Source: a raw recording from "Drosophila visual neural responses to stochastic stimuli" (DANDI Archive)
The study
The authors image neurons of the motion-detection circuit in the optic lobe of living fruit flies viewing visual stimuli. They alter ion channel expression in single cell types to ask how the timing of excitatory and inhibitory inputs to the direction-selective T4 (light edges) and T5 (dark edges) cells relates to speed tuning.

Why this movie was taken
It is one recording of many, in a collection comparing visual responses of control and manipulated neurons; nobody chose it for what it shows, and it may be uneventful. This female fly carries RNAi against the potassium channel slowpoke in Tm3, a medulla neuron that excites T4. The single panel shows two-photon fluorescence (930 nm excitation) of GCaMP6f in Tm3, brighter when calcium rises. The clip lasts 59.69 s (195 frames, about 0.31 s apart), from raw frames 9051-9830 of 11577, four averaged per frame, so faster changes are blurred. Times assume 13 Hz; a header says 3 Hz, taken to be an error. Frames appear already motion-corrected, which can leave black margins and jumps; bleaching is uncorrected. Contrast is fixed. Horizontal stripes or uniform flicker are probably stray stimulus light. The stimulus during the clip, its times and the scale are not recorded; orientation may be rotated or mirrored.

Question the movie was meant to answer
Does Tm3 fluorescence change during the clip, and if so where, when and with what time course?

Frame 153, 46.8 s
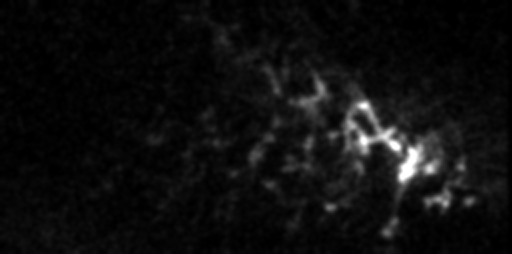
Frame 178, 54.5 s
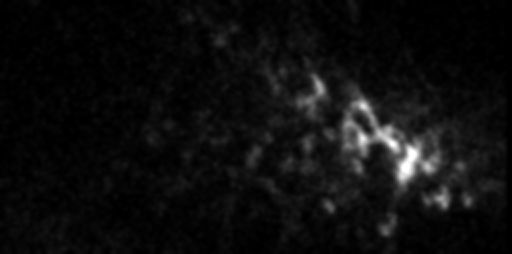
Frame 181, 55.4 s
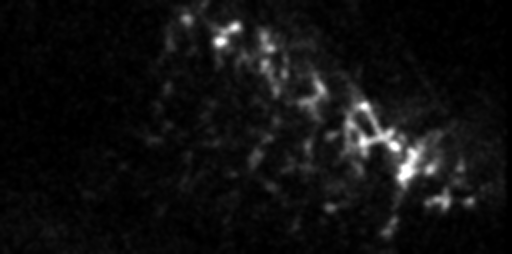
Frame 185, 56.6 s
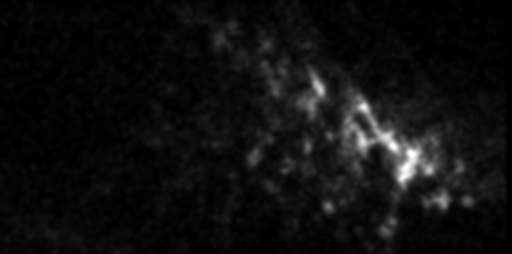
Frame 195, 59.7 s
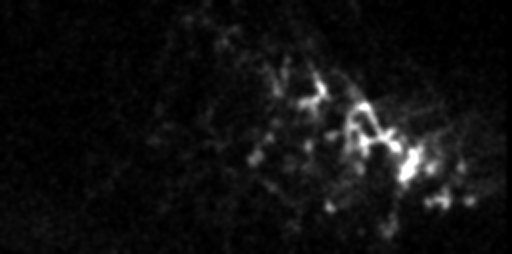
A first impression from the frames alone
One brief, strong calcium transient confined to Tm3 neurites that were nearly dark beforehand. Seen: these swellings are faint at 54.5 s, stand out strongly at 55.4 s, are still visible but dimmer at 56.0 s, and are almost gone by 56.6 s. The loop and cluster change little. The earlier notes measured a five- to sevenfold rise over about 0.6 s and half-decay of the joined pair in about 0.5 s. A fixed outline and recovery while the rest of the arbor stays recognisable make defocus unlikely. Established: Tm3 depolarizes to brightening and GCaMP6f reports calcium entry. Inference: a few neighbouring Tm3 cells were driven together, either by a small local brightening or by spontaneous or network activity. It happens once in about 60 s. The decay mixes sensor kinetics, four-frame averaging and any continuing input, so it does not measure slowpoke's role.

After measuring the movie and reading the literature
One brief local calcium flash in fly neurons
In an otherwise nearly unresponsive patch of fly visual neurons, one small group of branches lit up about three- to five-fold above rest for roughly a second, once in a minute, probably an ordinary response to light or a spontaneous burst, though the recording cannot say which.

What triggered this event cannot be tested: no stimulus log, unaveraged frames or calcium-independent marker is available. What follows rests on one event in one fly.

Tm3 neurons are columnar cells of the fly medulla that depolarise when light increases and excite T4 motion detectors (established). In this slowpoke-knockdown fly one small patch of labelled branches flashes once in 195 frames. The joined swellings rise to 6.4 times rest, the chain and distal swelling to about four to five times, and all decay with time constants of 0.45-0.69 s. Loop and cluster carry on unchanged.

The event is real. Focus alternates between frames, yet 18 of the 20 sharpest frames show these swellings dim; the other two are the event itself. Registration, background and striping are ordinary, and no repeat of the pattern exceeds 5%. Four-frame averaging blurs timing but could not produce it. The patch meets the picture's top edge, and the excerpt is 780 of 11577 raw frames, so 'confined' and 'once' apply only to what is in view.

The bead chain starts slightly early. I first read a three-step outward order, but the early frame is soft and the peak frame sharp; matching focus leaves the chain ahead and merges the pair and distal swelling. A pixelwise fit shows no gradient. This is weak evidence for movement.

Five other movies were checked. All are more strongly modulated than this clip. None of five has a comparable confined event; the detector recovered 30 of 30 injected events at dF/F 4 and 24 of 30 at 2.5, but 2 of 30 at 1, so small ones could be missed. One knockdown fly, rec_15983390, shows two waves crossing its labelled bands in opposite directions, probably responses to moving edges (inference). Their local size and decay overlap the main event, so it looks like a normal Tm3 transient in an unusual place.

A local brightening and a spontaneous burst are nearly equally likely. Against the first are its single occurrence and the silent remainder; against the second, none of five in other movies. Stressed tissue or an off-target cell is possible, because this arbor lacks the others' layering and responsiveness. Slowpoke cannot be blamed: none of two other knockdown flies shows it.

The paper could not be opened, so whether it shows this is unchecked. The nearest opened paper is FlpStop, with flash-evoked GCaMP6f transients in Tm3; only the partial place and unknown trigger are left as new. Aligning raw frames with the stimulus log would settle it.

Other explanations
1. Spontaneous or network-driven burst, about 38%. For: single, confined, and the clip lacks strong rhythmic modulation (detrended global SD/mean 0.036 against 0.146-0.38 in the five others). Against: 0 of 5 other movies have a confined event, with a detector that recovers 30 of 30 at dF/F 4; but those flies were mostly being driven, so this is not a fair test of rest. Missing test: darkness or the stimulus log.
2. Abnormal event in stressed tissue or an off-target cell type, about 17%. For: no clear layering, weak responsiveness, slow drift. Against: quick full recovery, normal kinetics. Missing test: cell-type identity.
3. Slowpoke loss as the cause, counted within rival 1, at most 5% alone. Against: 0 of 2 other knockdown flies show it.
4. Focus, motion, stray light or splice, under 3%.

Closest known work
Nearest, PMC5342825 (FlpStop; opened): two-photon GCaMP6f in Tm3 gives transient calcium increases to 25 ms flashes across its arbors, with compartment differences. Same: cell type, sensor, brief positive transient. Different: averaged, stimulus-locked, cac rather than slowpoke manipulated. Left as new: only that one such transient appeared in part of the labelled arbor, with unknown trigger.
PMC13211874 (opened): Mi1 responds transiently to light and has local spatiotemporal receptive fields; different cell type.
PMC5435463 (opened): Tm3 as an anatomical input to T4; no physiology of this kind.
PMC4243710 and PMC5606228 (tried): not in the open collection, not used as evidence. PMC7515906 (tried): no match to the words searched. Searches on spontaneous activity and slowpoke in visual neurons returned no matching report, but the search covers titles and abstracts only.

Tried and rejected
Focus: 18 of the 20 sharpest frames do not show the swellings bright. Stray light: flat. Smaller repeats of the pattern: none above 0.045. Stimulus rhythm in the main clip: at 10.15 s 6x median power in the pair, 0.4-4.5x elsewhere, amplitude under 4%. Against my own stagger reading: pixelwise half-rise fit R2 0.01, and focus matching removed the pair-before-distal step, so the earlier three-step outward order is withdrawn; only chain-first is kept. Late spread into the V: marginal. Detector control: events of dF/F 1 are mostly missed, 2 of 30.
Processing: four-frame averaging and 1 px smoothing blur the rise and decay and spread light locally, but cannot create a five-frame event in one region with flat background. The clip is 780 of 11577 raw frames, so 'once' applies only to this excerpt.

